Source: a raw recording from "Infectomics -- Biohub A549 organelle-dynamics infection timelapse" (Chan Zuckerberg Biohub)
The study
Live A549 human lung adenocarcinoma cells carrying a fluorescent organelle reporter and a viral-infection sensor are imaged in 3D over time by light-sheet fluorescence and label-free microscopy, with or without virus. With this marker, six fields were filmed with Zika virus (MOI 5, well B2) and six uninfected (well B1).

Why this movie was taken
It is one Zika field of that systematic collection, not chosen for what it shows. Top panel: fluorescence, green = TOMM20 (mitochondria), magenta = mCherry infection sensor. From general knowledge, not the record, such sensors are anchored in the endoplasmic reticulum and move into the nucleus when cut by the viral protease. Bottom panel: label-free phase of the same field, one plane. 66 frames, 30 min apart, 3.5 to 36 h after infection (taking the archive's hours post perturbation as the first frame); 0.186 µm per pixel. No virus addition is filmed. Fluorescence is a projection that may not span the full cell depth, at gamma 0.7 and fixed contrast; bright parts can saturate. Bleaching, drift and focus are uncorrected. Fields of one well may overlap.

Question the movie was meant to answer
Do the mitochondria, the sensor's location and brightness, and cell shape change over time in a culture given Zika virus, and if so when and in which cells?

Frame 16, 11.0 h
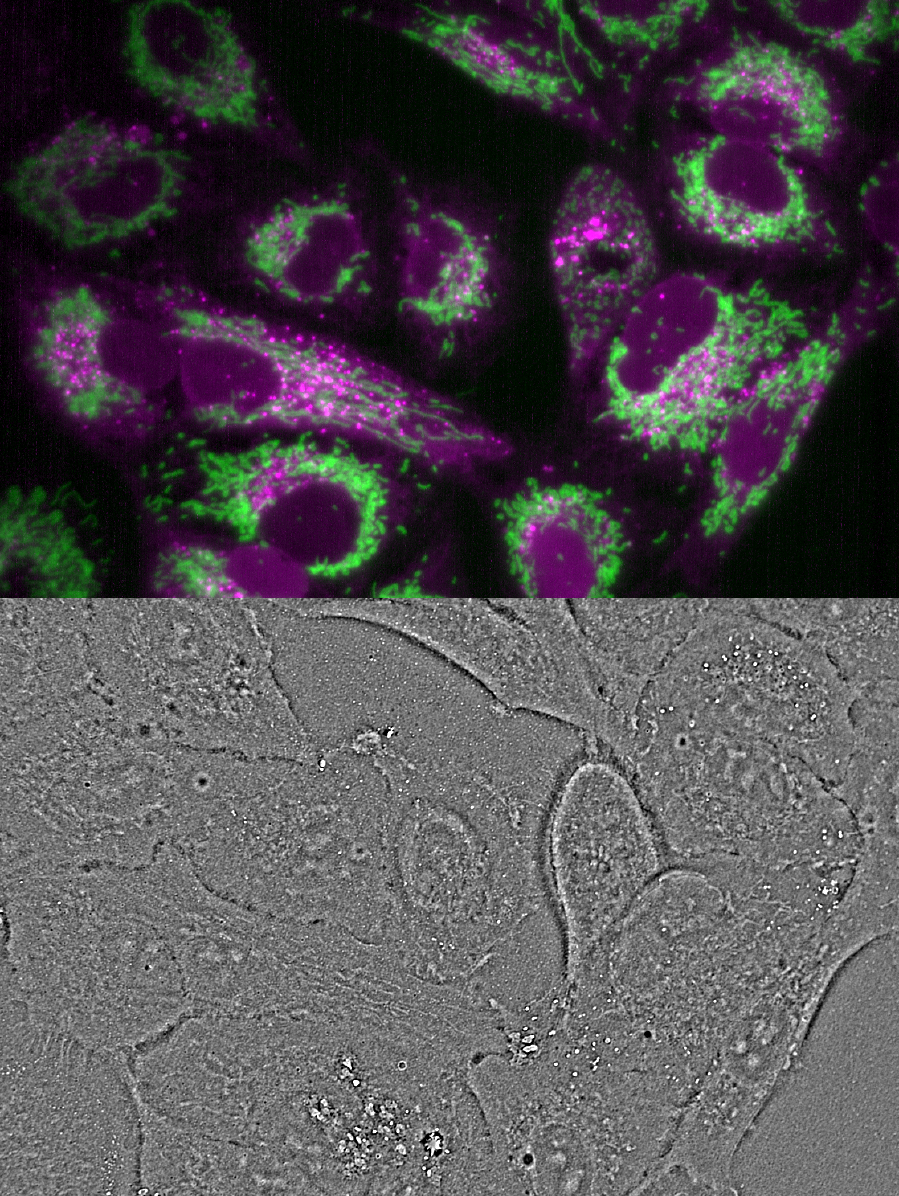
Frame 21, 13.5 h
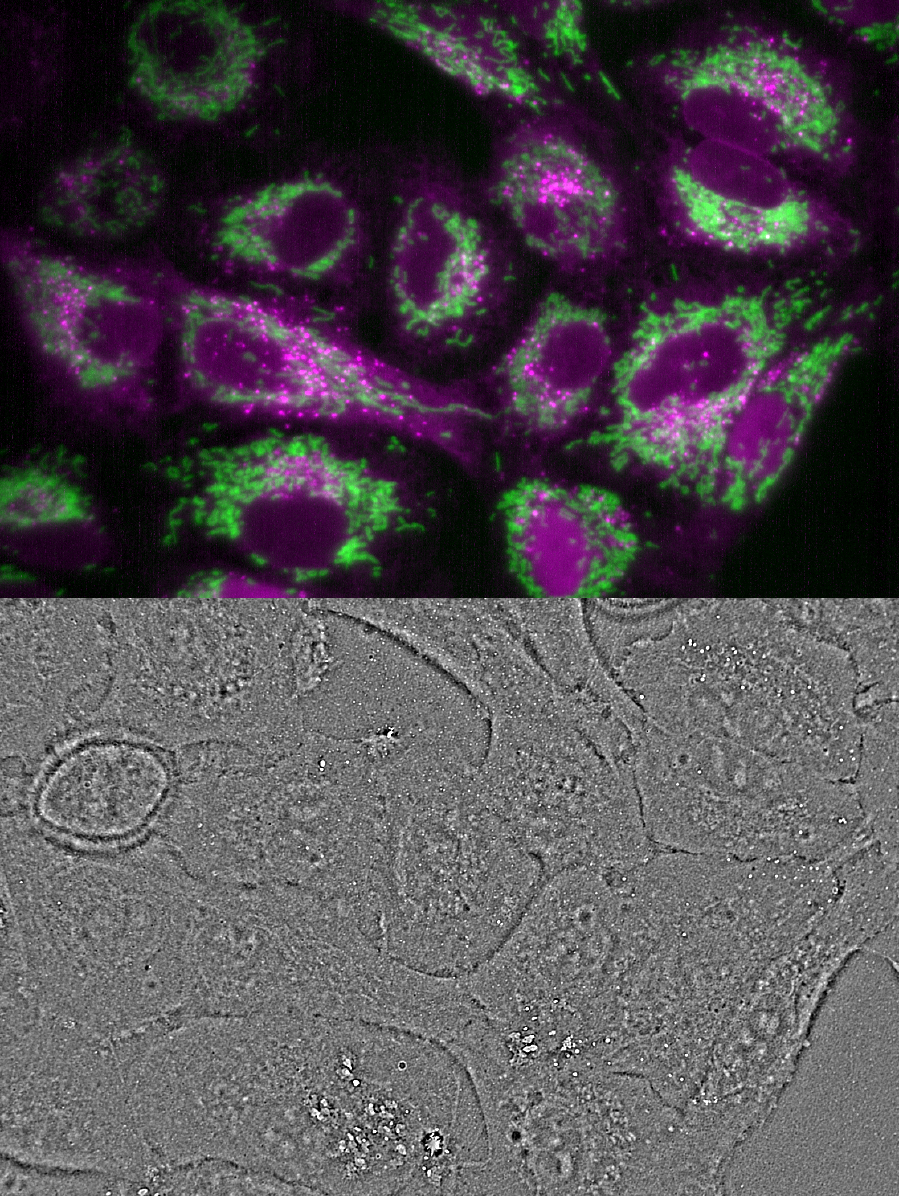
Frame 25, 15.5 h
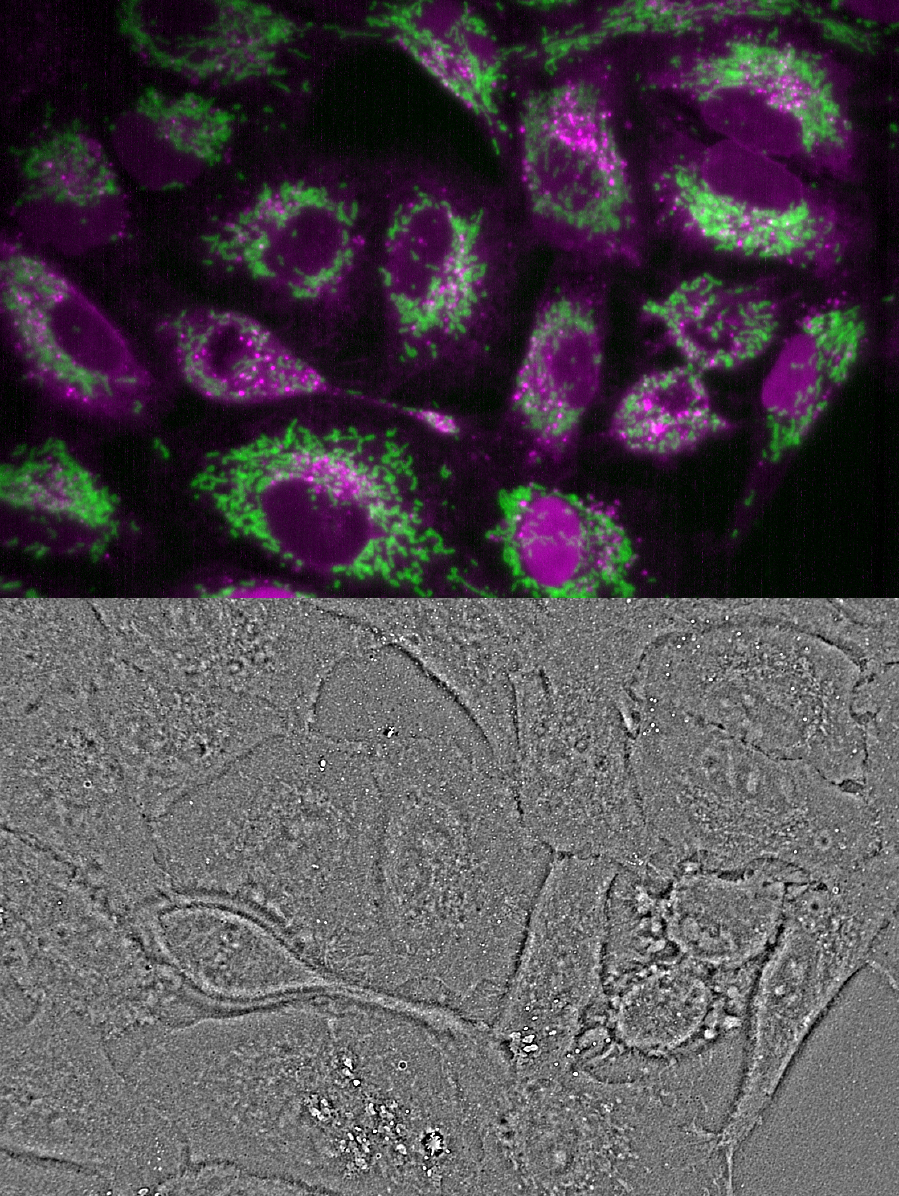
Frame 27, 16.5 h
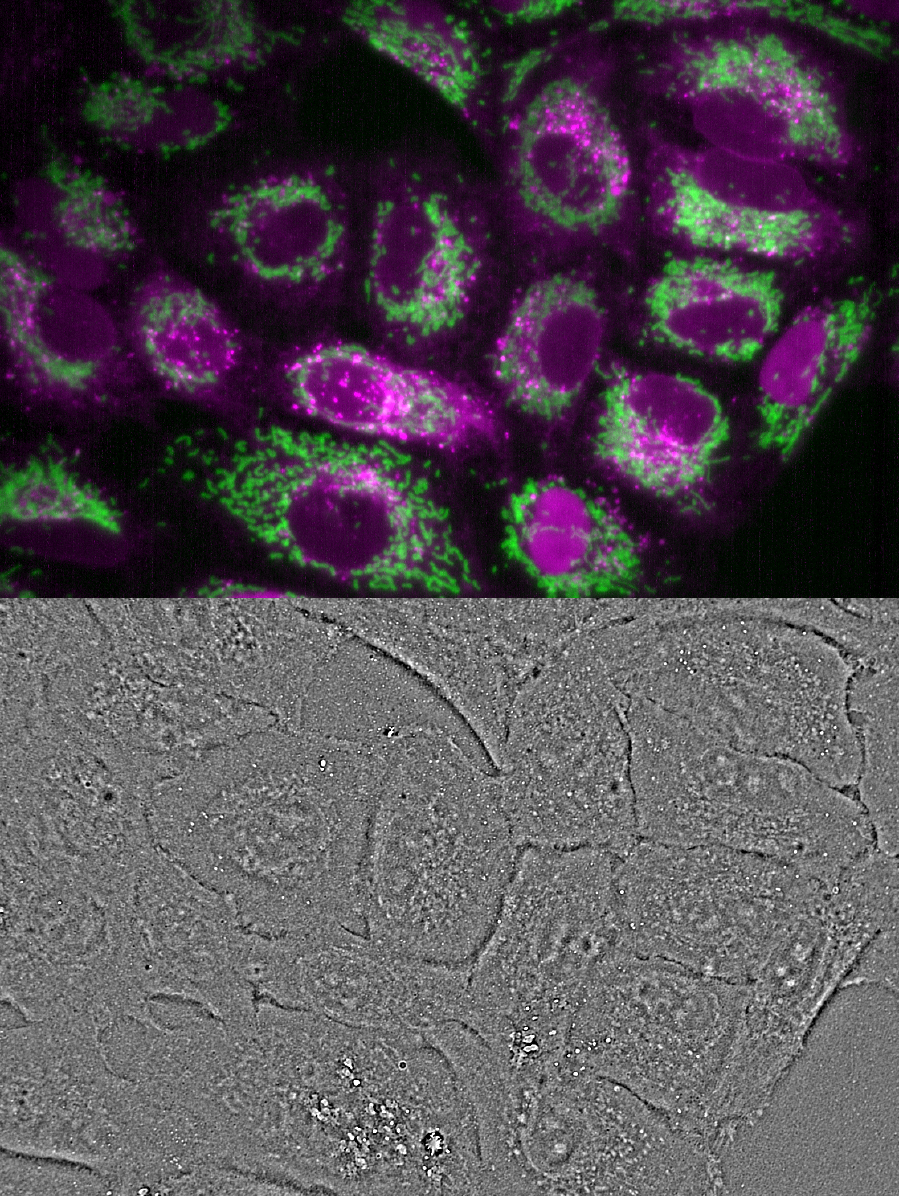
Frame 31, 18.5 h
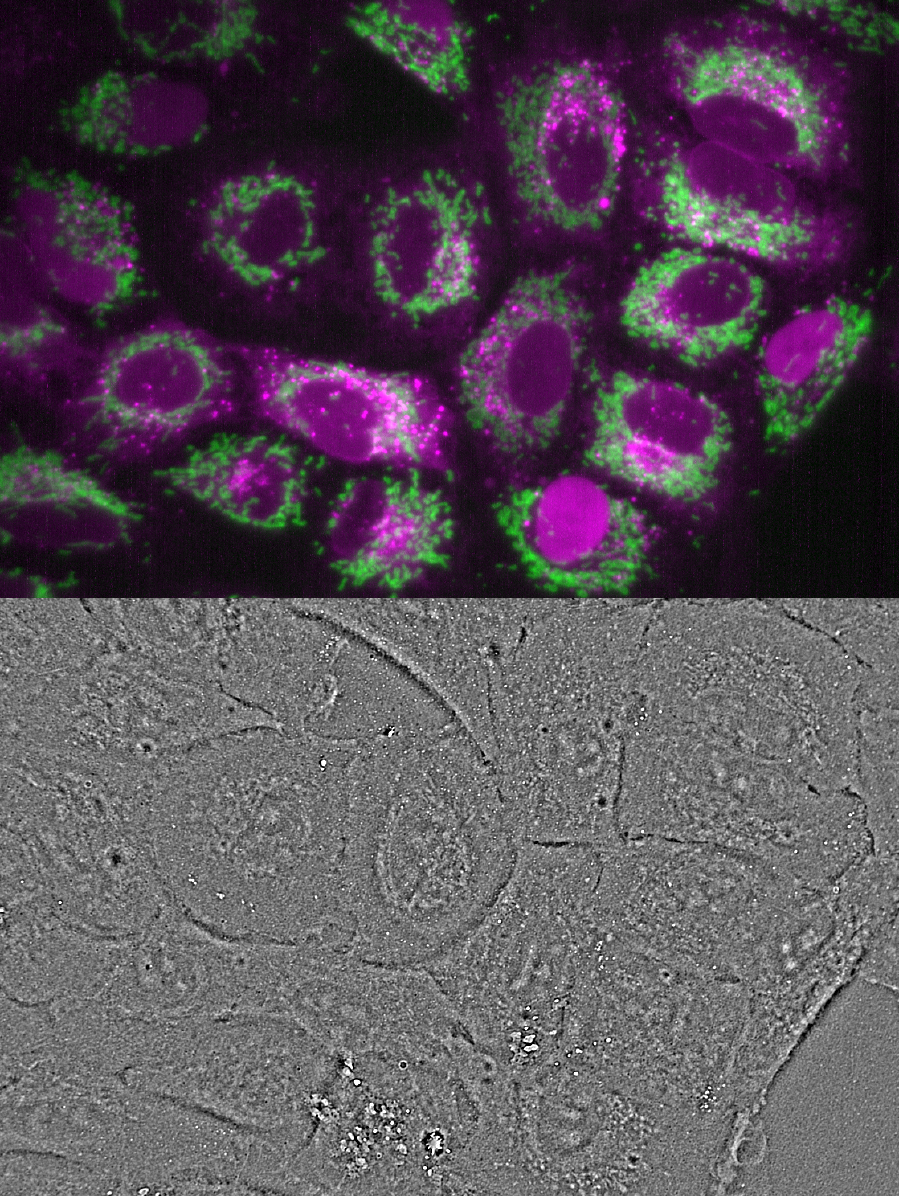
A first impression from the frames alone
Nuclear mCherry comes on by sister pair, nearly together within a pair and hours apart between pairs. Seen: both members brighten in all three pairs, at about 10.5/11 h, by 18.5/18.5 h, and at about 20-22 h, while at least four other sister pairs stay dim in both members. Two bright pairs were filmed being born from dim mothers (14 h and 11.5 h); the first pair is only a probable sister pair. Inference: the mother was infected before dividing and shared its viral genomes, or sisters inherit the same permissiveness or sensor level. Onset synchrony across a division would mean infection timing is carried through mitosis. Three pairs are few.

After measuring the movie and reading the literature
Sister cells share the same Zika infection fate
When a human lung cell in a Zika-treated culture divided, either both daughters later switched on the infection sensor (7 filmed pairs) or neither did (11), and in six of the seven bright pairs the signal began to rise so soon after birth that the infection was probably already in the mother.

Zika does not light up this culture evenly: some nuclei fill with cleaved sensor while neighbours stay dark. The first reader saw the split follow family lines, with sisters switching together. I followed nuclei through filmed divisions in five Zika fields of one well.

What fails first. Switching in step is not established: onset differences within pairs average 0.7-1.8 h, smaller than after shuffling, but no test is significant (p 0.07-0.32). No viral stain, blinded scoring or second well is available, so cause and mechanism are untested.

What holds is shared fate. The three bright pairs of the main movie are real, though for one the division was not filmed. Over all fields, 7 filmed pairs switched in both daughters, 11 in neither, and none was mixed by eye or when both a nuclear/cytoplasmic ratio and a nuclear rise were required. That joint rule was chosen after the fact; single rules give 1-4 mixed pairs of 18, mostly truncated or noisy tracks, yet each still exceeds random pairing (p 0.03 to 0.0006). With no mixed pair, chance is about 1 in 8,000. One more division, with an ambiguous track, could be a counter-example. Location does not explain it: nearest unrelated neighbours matched in 13 of 30 cases and distance-matched ones in 15 of 30.

Timing bears on cause. In six of the seven bright pairs the nucleus began to rise 3-6 h after the daughters separated (11 of 12 daughters; the other passed only a lower threshold, at 5 h). A published sensor in A549 cells first shows signal 8-9.5 h after infection (PMC5850402). I infer that those mothers were infected before dividing. The seventh pair, at about 10 h, fits separate infection as well. Stricter thresholds lengthen some lags, to 10 h or more in one pair, so the argument rests on first rise. Shared permissiveness may still choose which mothers are infected.

The projection, gamma and fixed contrast can distort intensity and hide part of a nucleus, and a nucleus under bright cytoplasm can look filled; the automatic counter made such false hits in control and early frames. They would not by themselves pair sisters, and eleven pairs divided and stayed dim. Several tracks near field edges are weaker.

That dividing cells hand on a cytoplasmic RNA replicon is expected from replicon lines (established knowledge). Left as new, within a limited search and papers read in passages, is the filmed pair-by-pair record for these 18 pairs: a new case of a known kind. A practical consequence is that infected sisters in such films should not be counted as independent.

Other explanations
1. Sisters share permissiveness or innate state and are infected separately: about 0.2. Fits concordance and fits P3; does not fit the 3-6 h lag in six pairs. It may still decide which mothers become infected.
2. Sisters share sensor level: about 0.05 as the whole cause. P2 and O3b have low sensor yet switch clearly (peak N/C 3.0-15), while bright-cytoplasm pairs D3 and O3c stay nuclear-dim. Low sensor could hide infection in the dimmest pair (O3a).
3. Local spread or neighbourhood: under 0.05. Non-sister matching is at chance, but uses only tracked or hand-listed cells.
4. Nuclear re-import after mitosis, focus, projection or bleaching: under 0.05. Eleven filmed pairs divide and stay dim, and the control divides without nuclear filling. Baselines start near birth, which compresses onset times in a pair and favours apparent synchrony.
5. Chance: unlikely for fate (p 0.03 to about 1e-4 across rules); not excluded for synchrony (p 0.07-0.32).

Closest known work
Nearest opened: PMC5850402 (passages around search terms). A549 cells with an ER-tethered Zika sensor; same cell line and readout; first nuclear signal at 8-9.5 h, none in mock. It names mitosis as a possible use; the passages returned hold no sister or daughter analysis. What is left as new is only the pair-by-pair filmed fate concordance (7 on, 11 off) and the short lag after birth in six pairs.
PMC9640912 (opened at passages): DENV sensor in U2OS, translocation from about 8 h, none in mock; no daughter-cell result in the passages.
Not opened, abstract starts only: PMC4697819, phage P22 carrier state passed to one daughter while the other becomes free, the opposite outcome in bacteria; PMC1635043, stable HCV replicon mouse cell lines (that replicons persist through division is established knowledge, at population level); PMC6039982, A549 pedigree correlations under a toxin, without virus; PMC5671993, HSV-1 onset varies by over 3 h between cells.

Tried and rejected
- Single-threshold fate rules gave 1-4 mixed pairs of 18 (3 in a check before O2d tracks were extended); reported above rather than dropped.
- My first lag figure, 2-5 h, was counted from the start of tracking; recounted from the first two-cell frame it is 3-6 h.
- Apparent mixed pair in other5 (mitosis at frame 10): the cell that later brightened had probably moved in from the left; left out as ambiguous.
- Excluded: daughters of mothers already on (other4 frames 27-29, other5 frame 34), cells whose sister left the field (main upper edge; other2 lower edge), binucleate-looking nuclei in other5, and several late dim-dim divisions not tracked.
- First tracker slid onto cytoplasm in dim cells; rerun. O3a, D4b and O5d remain noisy.
- Tests that cannot be run here: antigen or RNA staining, blinded rescoring, an independent well. The sixth Zika field is not offered.
- A check gave no output; redone as checks.

